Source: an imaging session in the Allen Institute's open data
# Repetition cuts the response short in deep primary visual cortex

When a picture is shown again and again, visual cortex responds less. In the deep excitatory neurons described here, the loss has a particular shape. The cells begin their response to a much-repeated picture at nearly full strength, then fall back within about a tenth of a second. When the picture has just changed, they start no more strongly but keep going. Their first burst mainly says which picture is on the screen, and what follows reflects how much it has lately been repeated.

Two other things stand out. Two-thirds of the changes that the mouse officially missed were followed by a lick that came slightly too late, and the cells signalled them as clearly as the hits. And the few cells that seemed to announce a missing picture turned out to be among the busiest on a plain grey screen.

All measurements come from one session in one mouse. Results from other work, and guesses, are marked as such.

## The circuit and the task

The 136 cells lay in one plane of primary visual cortex (V1), 375 µm below the surface. This depth is nominally upper layer 5, close to the border with layer 4. From general anatomy, excitatory cells here combine input from the thalamus and the upper layers, and many send the result to other cortical areas or to subcortical targets. The cells made the calcium indicator GCaMP6f, which brightens when they fire, and were imaged 31 times a second. Silent cells are easily overlooked, so the responsive fractions below are probably generous. Around the cells lies the neuropil, a mesh of axons and dendrites whose glow pools the activity of many other neurons. An estimate of that glow has been subtracted from the cells' signals.

The mouse, a male of three and a half months, ran on a disc and watched natural pictures flash for 250 ms, separated by 500 ms of grey. One picture repeated until it was replaced by another, and licking within about three-quarters of a second of the change earned water. Licking early postponed the change. The mouse knew the eight pictures from 12 earlier sessions. One thing was new that day: for the first time, flashes were occasionally left out. The hour held 4,647 flashes, 133 changes and 154 omissions. Five minutes of grey screen came before and after it, and ten showings of a 30-second film closed the session. The mouse was moving for 90% of the task, so this is mostly the cortex of a running animal.

## 1. Small groups of cells divide up the pictures and the time between them

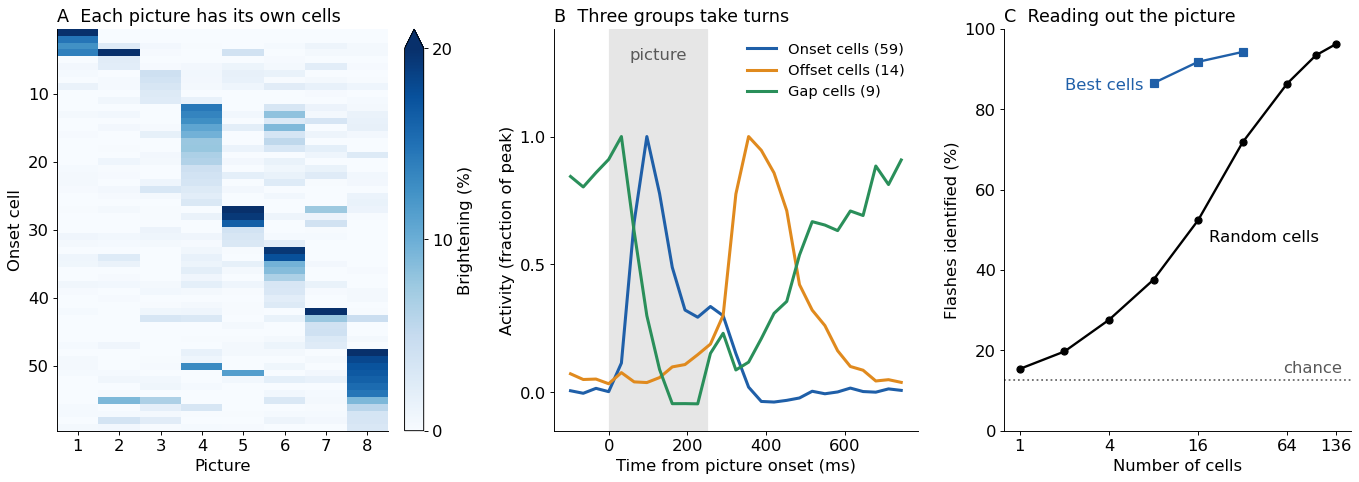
Fifty-nine cells (43%) brightened reliably, by at least 2%, when a repeated picture appeared. These onset cells were very selective: 35 answered only one of the eight pictures and 19 answered two (panel A). Each picture recruited between 4 and 19 cells, or 3–14% of the population. Most peaked about 100 ms after the picture appeared. Cells that preferred the same picture lay no closer together than other cells.

Fourteen offset cells responded when a picture vanished, peaking 70–300 ms after it had gone. They were selective too, and 11 of them answered only one or two pictures. Nine gap cells, described in section 5, were silenced by pictures and became active as the grey interval wore on. Only three cells belonged to two groups. Each flash therefore engages three nearly separate sets of neurons in turn (panel B).

Together the cells identified the picture on 96% of single flashes that the readout had not been trained on, where chance is 12.5%. Sixteen random cells gave 52% and 64 gave 86%. Eight well-chosen cells, one for each picture, gave 87% (panel C). A few dependable specialists are thus enough, but they are not essential: without the best eight, the rest still gave 91%.

The code is brief. With the indicator's afterglow discounted, accuracy fell to 51% during the offset responses, to 23% just before the next flash and to 16% during an omission. Little of the previous picture survives in these cells' activity at the moment when the mouse needs to compare it with the next one.

Such selectivity probably arises because a cell crosses its firing threshold only when a picture closely fits its receptive field. Offset cells may be those for which the return to grey supplies the right change in local contrast.

## 2. A change prolongs the response without strengthening its start

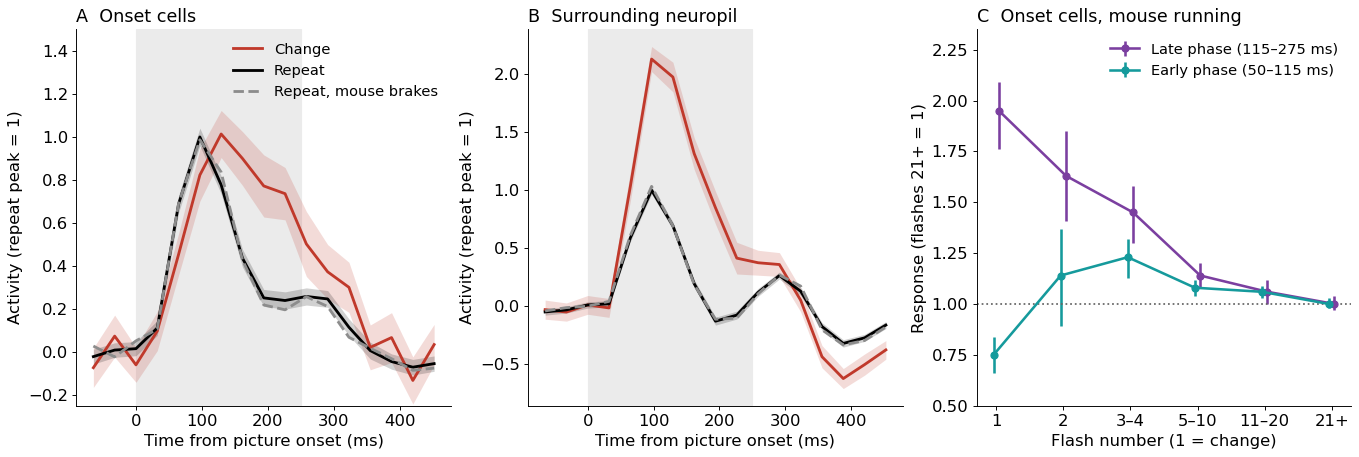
The onset cells' response has an early phase, about 50–115 ms after the picture appears, and a late phase, about 115–275 ms. On a repeat, their average activity peaked at 100 ms and had dropped to a quarter of that by 200 ms, although the picture was still on the screen. When the same picture arrived as a change, activity reached about the same height but stayed up (panel A, where bands are 95% intervals).

The late phase was 2.0 times larger on changes than on repeats (95% interval 1.8–2.2), and it was larger in 48 of the 59 cells. The early phase was only 0.76 times as large (0.68–0.83). That early deficit is the less secure result. It disappears if the neuropil is left in, and calcium left over from the previous flash may make the indicator more sensitive on repeats. Under no treatment of the neuropil, however, was the early response to preferred pictures appreciably enhanced, while the late phase always grew by 1.9 times or more.

The early phase alone identified the picture on 84% of flashes, but it told a change from a repeat only weakly. It scored 0.61 on a scale where 0.5 is chance and 1 is perfect, or 0.70 with a separate readout for each picture. The late phase scored 0.80 with all cells, 0.73 with 64 and 0.63 with 16. Change is a weaker and more uneven message than identity. The ten cells that responded most to repeats gained only 15% in total on a change, whereas the other onset cells gained 59%. The late phase more than doubled for four pictures but grew only 1.1–1.3 times for three others.

Movement does not explain the prolongation. Speed and pupil size were similar as changes and comparison repeats arrived. The mouse also braked on 355 of those repeats, and they evoked the ordinary short response (dashed line).

The neuropil shows that the rule does not hold for the whole circuit. Its response to a change was already doubled in the early phase (panel B). Some nearby axons, dendrites or unresolved cells therefore respond more to a change from the start.

This task cannot separate relief from adaptation from an active signal of surprise. Modelling of it has shown that synapses which weaken with use could hold the memory of the last picture (PLoS Computational Biology, 2021, PMC8480767). That fits the neuropil, and it fits the lack of lasting activity. Taken alone, it would predict a smaller early phase on repeats in the onset cells too. My guess is that repetition weakens excitation and fast inhibition together, sparing the first burst, while the recurrent excitation that would sustain it fails or is overtaken by slower inhibition.

On repeats the neuropil dipped at 200 ms and rebounded near 300 ms. This resembles one cycle of the 5 Hz rhythm that familiar stimuli evoke in V1 (Journal of Neuroscience, 2021, PMC8018737). Here the rebound cannot be separated from a response to the picture's disappearance.

## 3. The cells adapt over seconds but do not tire over the hour

The late phase wore down over several flashes (panel C above). While the mouse was running, it stood at 1.95 times its final level on the change and 1.63 on the second flash, a figure resting on only 18 occasions. It was 1.45 on the third and fourth flashes and 1.14 on the fifth to tenth. About half of the excess was gone in two seconds. The early phase also declined slightly, from about 1.2 on the third and fourth flashes.

Reward disguises this time course. While the mouse stood drinking, the late phase sank to 0.6 of its final level on the second flash. Averaged over all trials, adaptation therefore looks complete after a single flash. Slowing down explains little of this, since fast running raised the early phase 1.3 times but the late phase only 1.1 times. After unrewarded changes, with movement matched, the gradual decline reappeared: 1.5 on the second flash and 1.35 on the next two.

Recovery is slow compared with the flash cycle. An omission stretched the pause from 0.5 to 1.25 seconds, yet raised the next late phase by only 16%. The trace left by a picture thus outlasts the activity that the picture evokes, as expected if it is held in synapses or in cells' excitability, here or upstream.

Across the hour, the onset cells as a group did not tire. During running, their response in the last quarter was 1.02 times that in the first, after a temporary rise of 17% in the third. Eleven cells strengthened and 5 weakened, perhaps partly because the tissue slowly drifted. A readout trained on the first quarter still identified 96% of pictures in the last. Meanwhile the neuropil's response to repeats fell by 32% and the pupil widened by 21%. One possibility is that diffuse background responses keep habituating while well-tuned cells are protected. Another is that rising arousal offset a decline in the cells.

## 4. Most missed changes reached both the cortex and the legs

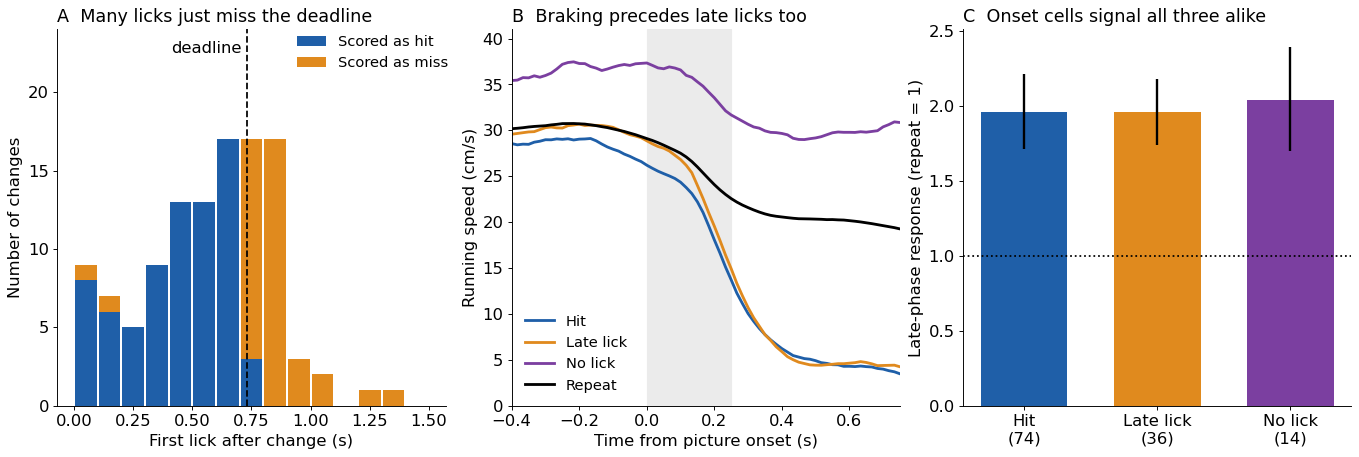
The mouse earned water on 74 of 128 scored changes, a modest 58%. But on 36 of the 54 misses it licked within about 0.3 seconds after the deadline (panel A). Comparable repeats that had drawn no lick by then drew such a late one only 15% of the time. Only 14 changes drew no lick within 1.5 seconds.

The late licks were not simply reactions to the next flash. On all 35 of these trials that began with the mouse running, it had at least halved its speed before the deadline. It braked along much the same path as on hits (panel B). Overall, the running mouse braked for 88% of changes, against 41% of repeats matched for speed and time since the last lick.

The mouse also guessed a great deal. It typically stopped to lick every four or five seconds, ending 646 of 797 trials early, and it licked on 8 of 18 sham changes (44%). On 19 of its hits it had already slowed before the picture changed. Its score thus includes lucky guesses and leaves out real detections that came too late.

The onset cells did not distinguish these outcomes. Their late phase was 1.96 times the repeat level on hits, 1.96 on late licks and 2.04 on the few trials with no lick (panel C). The pattern across all cells could not predict hit versus miss either. Nor did false alarms come with a false change signal: the late phase was slightly smaller on repeats that drew a lick.

These cells report the stimulus, and the failures probably arise further on, in deciding to act and in switching from running to licking. Whether the mouse uses the late phase is unknown. Braking for changes departed from braking for repeats at about 170 ms, only some 40 ms after the cells' late responses diverged. An earlier signal, such as the one in the neuropil, may start the movement.

## 5. Nine cells climb while the screen stays blank

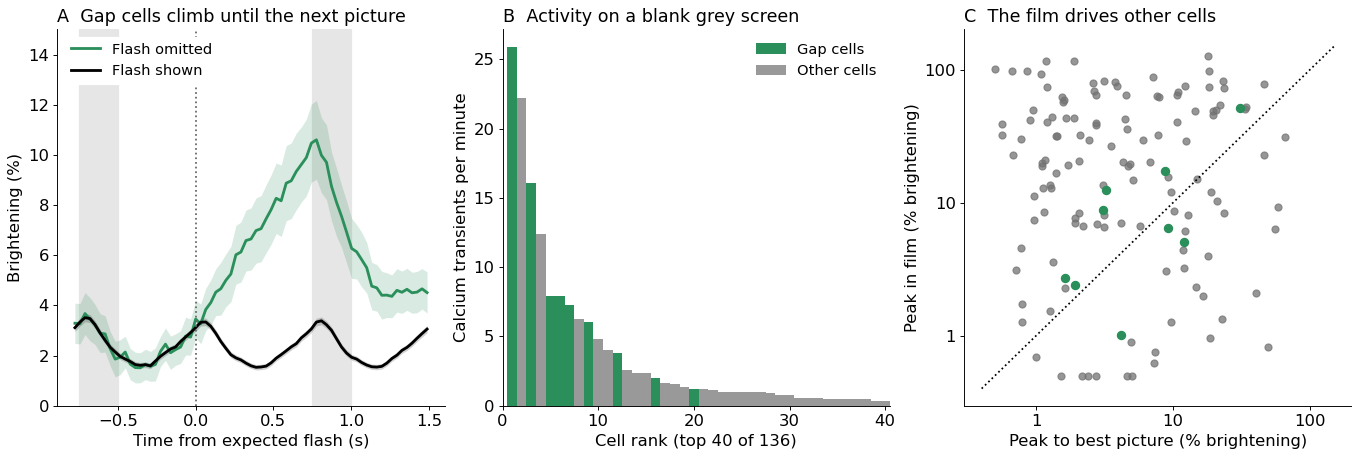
When a flash was omitted, the onset cells that preferred the expected picture did nothing. Their activity was within a few percent of zero, relative to a real flash. They supplied no stand-in for the missing picture.

Nine other cells (7%) grew steadily more active. Their average brightening rose from 1.5% early in the gap to 3.5% when the flash was due, and to 10.5% by the time the next picture arrived (panel A). One cell reached 43%, while the median cell reached 7% and climbed clearly in only about a third of omissions. Every one of the eight pictures suppressed the group, within about 150 ms.

This looks like a signal of surprise, but several facts favour a plainer reading. The climb began in ordinary gaps too, before anything had gone wrong. The same cells were active through minutes of grey screen after the task, when no flash was due. The climb also depended on behaviour: it added about 10 percentage points during fast running and under 1 when the mouse was nearly still, which usually meant licking.

The omission response grew nearly fourfold from the first quarter of the hour to the last, which might suggest learning on this first day of omissions. Yet the climb in ordinary gaps grew about as much. A general rise in these cells' excitability, accompanying the widening pupil, could explain both.

Nor did the cells mark the moment when the flash was due. Their brightening steepened, but the indicator accumulates recent activity. The underlying activity rose about as fast after that moment as in ordinary gaps (ratio 0.9, interval 0.6–1.3). Only gaps of varied length could rule expectation out.

In other work on this task, inhibitory VIP cells in the upper layers ramp between familiar pictures and through omissions. Only 2.3% of excitatory cells there responded to omissions, by a different criterion (eLife, 2020, PMC7043888). Cells suppressed by visual contrast are also a long-recognised minority in the visual system (eLife, 2020, PMC7591255). The gap cells may be deep excitatory members of that class, released as picture-driven inhibition fades, perhaps with help from VIP cells, which inhibit other inhibitory cells.

## 6. Activity without a stimulus belongs to a different few cells

During nine minutes of grey screen, 70 of the 136 cells produced no clear calcium transient, meaning a brightening of at least 10%. Ten cells produced 74% of all transients. All nine gap cells ranked among the 20 most active (panel B), although five were nearly silent on the grey before the task. The nine supplied 49% of the transients on grey, against 9% during the task and 3% during the film. Their own rate less than doubled on grey, while that of the other cells fell by four-fifths.

The onset cells dropped from 5.3 transients a minute in the task to 0.6 on grey. Responsive cells sharing a preferred picture fluctuated together from flash to flash more than other pairs did (correlation 0.040 against 0.005). On grey, the difference was within chance (0.003 against 0.001). That gives no sign that they replayed the pictures as groups, though most were too quiet for a strong test.

One cell outside these groups changed its habits completely. It produced 6 transients in the first 65 minutes, 199 in the five minutes of grey after the task, and none during the film. The cause is unknown, but a cell that seems silent for an hour can evidently become the busiest in the field.

In this running mouse, a blank screen leaves most cells quiet and favours the few that pictures suppress. Weak shared activity and single spikes could have gone unseen.

## 7. Most quiet cells answered other scenes

Fifty-six cells showed no onset, offset or omission response in the task. The film drove 44 of them reliably. Altogether, 103 cells (76%) followed the film from one showing to the next. Average activity was twice that in the task, though the film had no grey gaps and came when the pupil was wider. Sixty-seven cells brightened by more than 20% at their best moment in the film, whereas only 17 did so for their best repeated picture. A cell's strength of response to the pictures said nothing about its strength in the film (rank correlation −0.01, panel C).

It is tempting to conclude that long training had suppressed responses to the pictures. But the film also offers many more scenes. In eight randomly chosen quarter-second pieces of it, only about 28 cells passed the 20% mark, even with the help of afterglow from earlier scenes. The eight pictures, when they arrived as changes, drove 27.

Variety can therefore account for most of the film's advantage, and the rest could be short-term adaptation. The sparse activity in the task probably reflects narrow tuning in a responsive population. Each familiar picture finds its few cells, and how long those cells stay active depends on how recently they have seen it.

